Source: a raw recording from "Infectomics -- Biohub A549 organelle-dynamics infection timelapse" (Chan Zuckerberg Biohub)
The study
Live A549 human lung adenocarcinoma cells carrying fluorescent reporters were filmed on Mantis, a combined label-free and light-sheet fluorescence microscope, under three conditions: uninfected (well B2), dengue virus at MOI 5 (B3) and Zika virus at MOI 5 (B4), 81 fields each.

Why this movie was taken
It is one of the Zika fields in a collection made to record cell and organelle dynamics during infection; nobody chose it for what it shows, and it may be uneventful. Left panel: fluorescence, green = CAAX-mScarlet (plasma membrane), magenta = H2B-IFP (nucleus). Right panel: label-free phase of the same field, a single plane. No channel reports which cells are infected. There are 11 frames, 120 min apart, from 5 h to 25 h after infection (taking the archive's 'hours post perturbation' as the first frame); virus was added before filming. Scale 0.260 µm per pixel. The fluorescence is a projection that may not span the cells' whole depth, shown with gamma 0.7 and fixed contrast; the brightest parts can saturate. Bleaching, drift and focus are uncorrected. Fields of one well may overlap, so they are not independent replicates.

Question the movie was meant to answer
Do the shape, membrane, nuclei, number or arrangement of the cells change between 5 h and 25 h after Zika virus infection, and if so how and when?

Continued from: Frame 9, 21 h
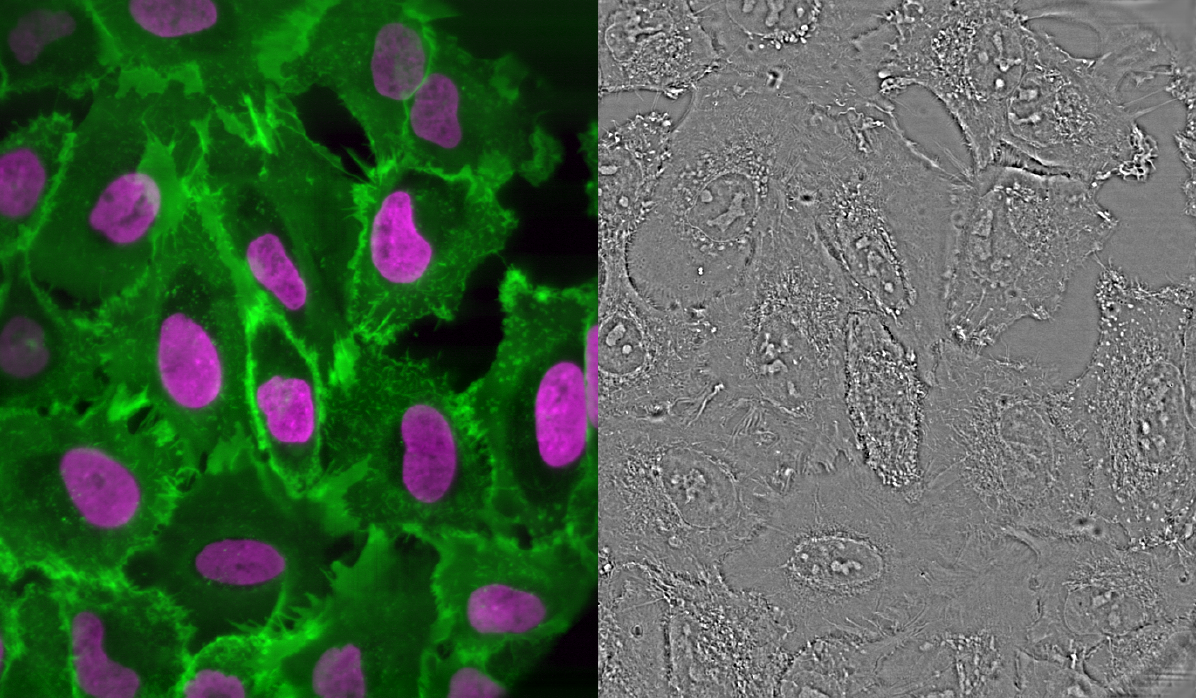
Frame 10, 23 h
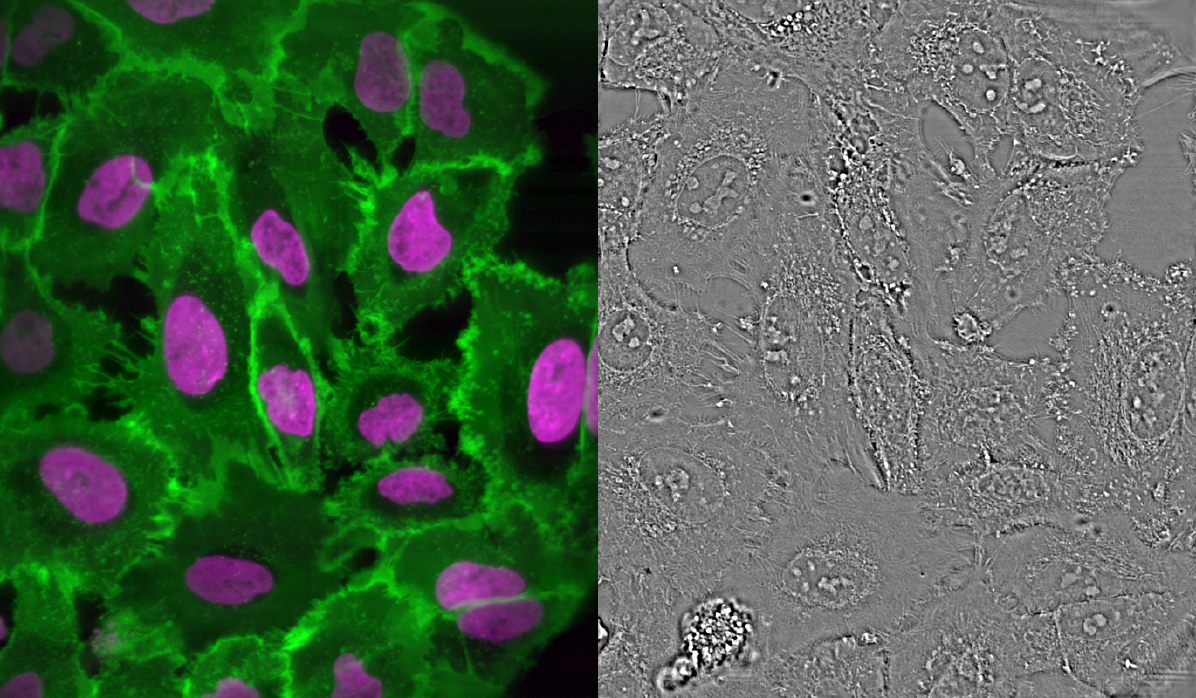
The sheet now shows its clearest division so far and its first strong candidate for a cell death. Right of the diamond cell, one cell with a large oval nucleus has become two with smaller, lobed nuclei about 18 µm apart and a CAAX-rich boundary between them. Together they hold about as much H2B as the single nucleus did, and they look like daughters still re-expanding, although mitosis itself fell between frames. The earlier lower-right candidates now lie pressed together, so their separation was not steady; the upper one still holds its 21 h amount of H2B, which argues against a second division there.

Near the lower-left edge, the spread cell with the bent nucleus has been replaced by a shrunken membrane smear, dark gaps and a blebbed, highly refractile body. H2B there is reduced to a cluster of small specks, consistent with fragmented or largely lost chromatin, so the cell probably retracted and died. A dead cell settling there while the bent-nucleus cell moved to the field edge is less likely. One such event cannot be assigned to Zika.

The diamond cell has become less granular as it flattens, favouring reversible crowding over progressive damage. Left of it, retraction has reopened strand-crossed holes, while the right-hand cell has advanced into the large gap.

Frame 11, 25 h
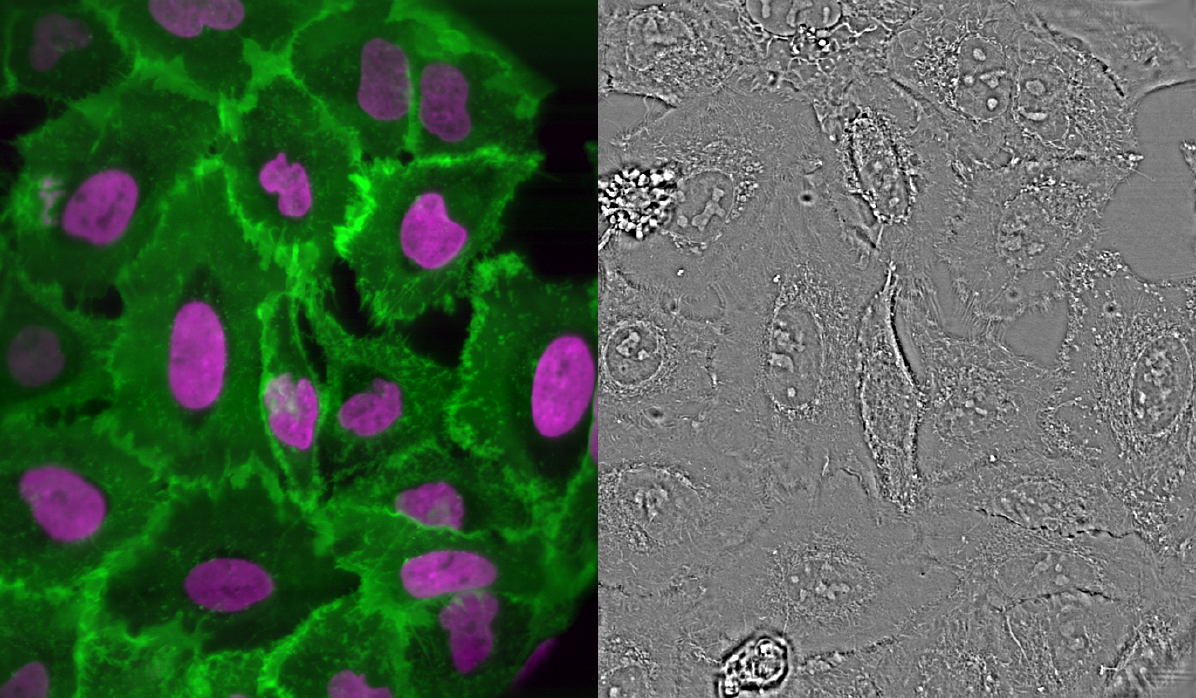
The cells end the movie still migrating and remodelling contacts, with new support for division and a probable second death. The likely daughters right of the diamond cell have moved from about 18 to 29 µm apart, consistent with respreading after cytokinesis. The lower-right pair has drawn only slightly apart, from about 11 to 15 µm.

Above the diamond cell, a neighbour's nucleus has shifted about 16 µm away from it and become deeply indented, with phase-dense cytoplasm bunched around it. Rear retraction and squeezing would explain this; uncondensed chromatin argues against mitosis. The diamond cell has stretched into a smoother spindle, while CAAX-rich structures over its nucleus have become more conspicuous, probably membrane folds or juxtanuclear vesicles.

At the upper-left edge a nucleus has disappeared, its cell's border has gone, and a blebbed refractile body sits there with small clumps of H2B. That cell probably died with its chromatin broken up. The earlier body, now more compact, still lies near the lower-left edge with hardly any H2B left, so the new one is unlikely to be the same body drifted. By 25 h, most cells remain spread and joined; two probable deaths within 4 h are too few to assign to Zika, though late or subtle damage cannot be excluded.

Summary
These A549 cells behave as a mobile epithelial sheet. Protrusions probably pull each cell forward, adhesions and contacts hold it, and rear retraction breaks some links; the fastest nuclei move about 20 to 30 µm in 2 h. At 5 h, separated clusters and a lone cell face broad open areas. By 11 h, cells have joined and bridged gaps, with CAAX-rich fibres between them. From 13 to 23 h, holes close and reopen while cells trade neighbours, so contact remains reversible. One cell is squeezed from 15 h into a granular diamond, then becomes a smoother spindle by 25 h. Although more substrate is covered at 25 h, about 20 nuclei are visible at both ends, counting those cut by the edge. Spreading and migration therefore explain much of the covering, though cells also cross the field borders. Likely divisions appear at 7, 19 and 23 h, all without a captured mitotic figure. Blebbed, refractile bodies with broken-up H2B replace one cell at 23 h and another at 25 h, so two cells probably died. Most cells remain spread and joined.

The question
The movie answers partly. Shape and arrangement clearly change: separated cells at 5 h become a more continuous sheet by 11 h and keep remodelling through 25 h. CAAX-rich ruffles, fibres and borders come and go, while nuclei bend and sometimes recover. None of this is special to infection: cells in three uninfected fields also spread, close gaps, divide and carry notched or lobed nuclei. Visible nuclear number changes little here, and other fields disagree (approximate automated counts, 16 to 32, 29 to 30 and 12 to 14 uninfected; 8 to 18 and 7 to 16 in two other Zika fields), so migration and starting density hide any effect on proliferation.

Late death is the one hint. Dense blebbed bodies are present at 23 to 25 h in all three Zika fields viewed and were not evident at those times in the three uninfected ones, although one uninfected field had two at 17 h. Infected cells are unmarked, the fields come from one well per condition and differ in density, and the bodies are few, so this suggests a virus effect but does not show one. In other work, wild-type A549 cells infected with Zika at low dose kept their confluence for six days, whereas cells lacking RIG-I died (PMC7349056). This field argues against widespread rounding or detachment by 25 h, but not against subtle or later effects.

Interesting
Nuclear deformation appears largely reversible. A lower nucleus folded at 9 h was smooth at 11 h, while another was deeply indented at 25 h. Changing cytoskeletal load or weaker lamina could explain this; I am fairly confident about the shape changes, not the cause, and uninfected nuclei deform too. Track nuclei more often, with actin and lamin A/C labels and myosin inhibition, in infected and uninfected cells.

The late blebbed bodies may mark the start of virus-induced death. Confidence is low, because there are two here and a handful elsewhere. Count them blind in all 81 fields per well, film beyond 25 h, and add a caspase-3 reporter with staining for viral envelope or NS3.

The diamond cell became densely granular when narrow (17–21 h), then smoother while still slender. Crowding or temporary stress would fit; confidence is moderate because this is one cell and a single phase plane. Measure its volume in three dimensions and confine uninfected cells.

CAAX-rich patches lie over several nuclei, already at 5 h and in the diamond cell at 25 h; similar patches occur in uninfected fields, so they need not reflect virus. They could be recycling endosomes, Golgi membrane or surface folds; confidence in their identity is low. Use Rab11 and Golgi markers with optical sections.

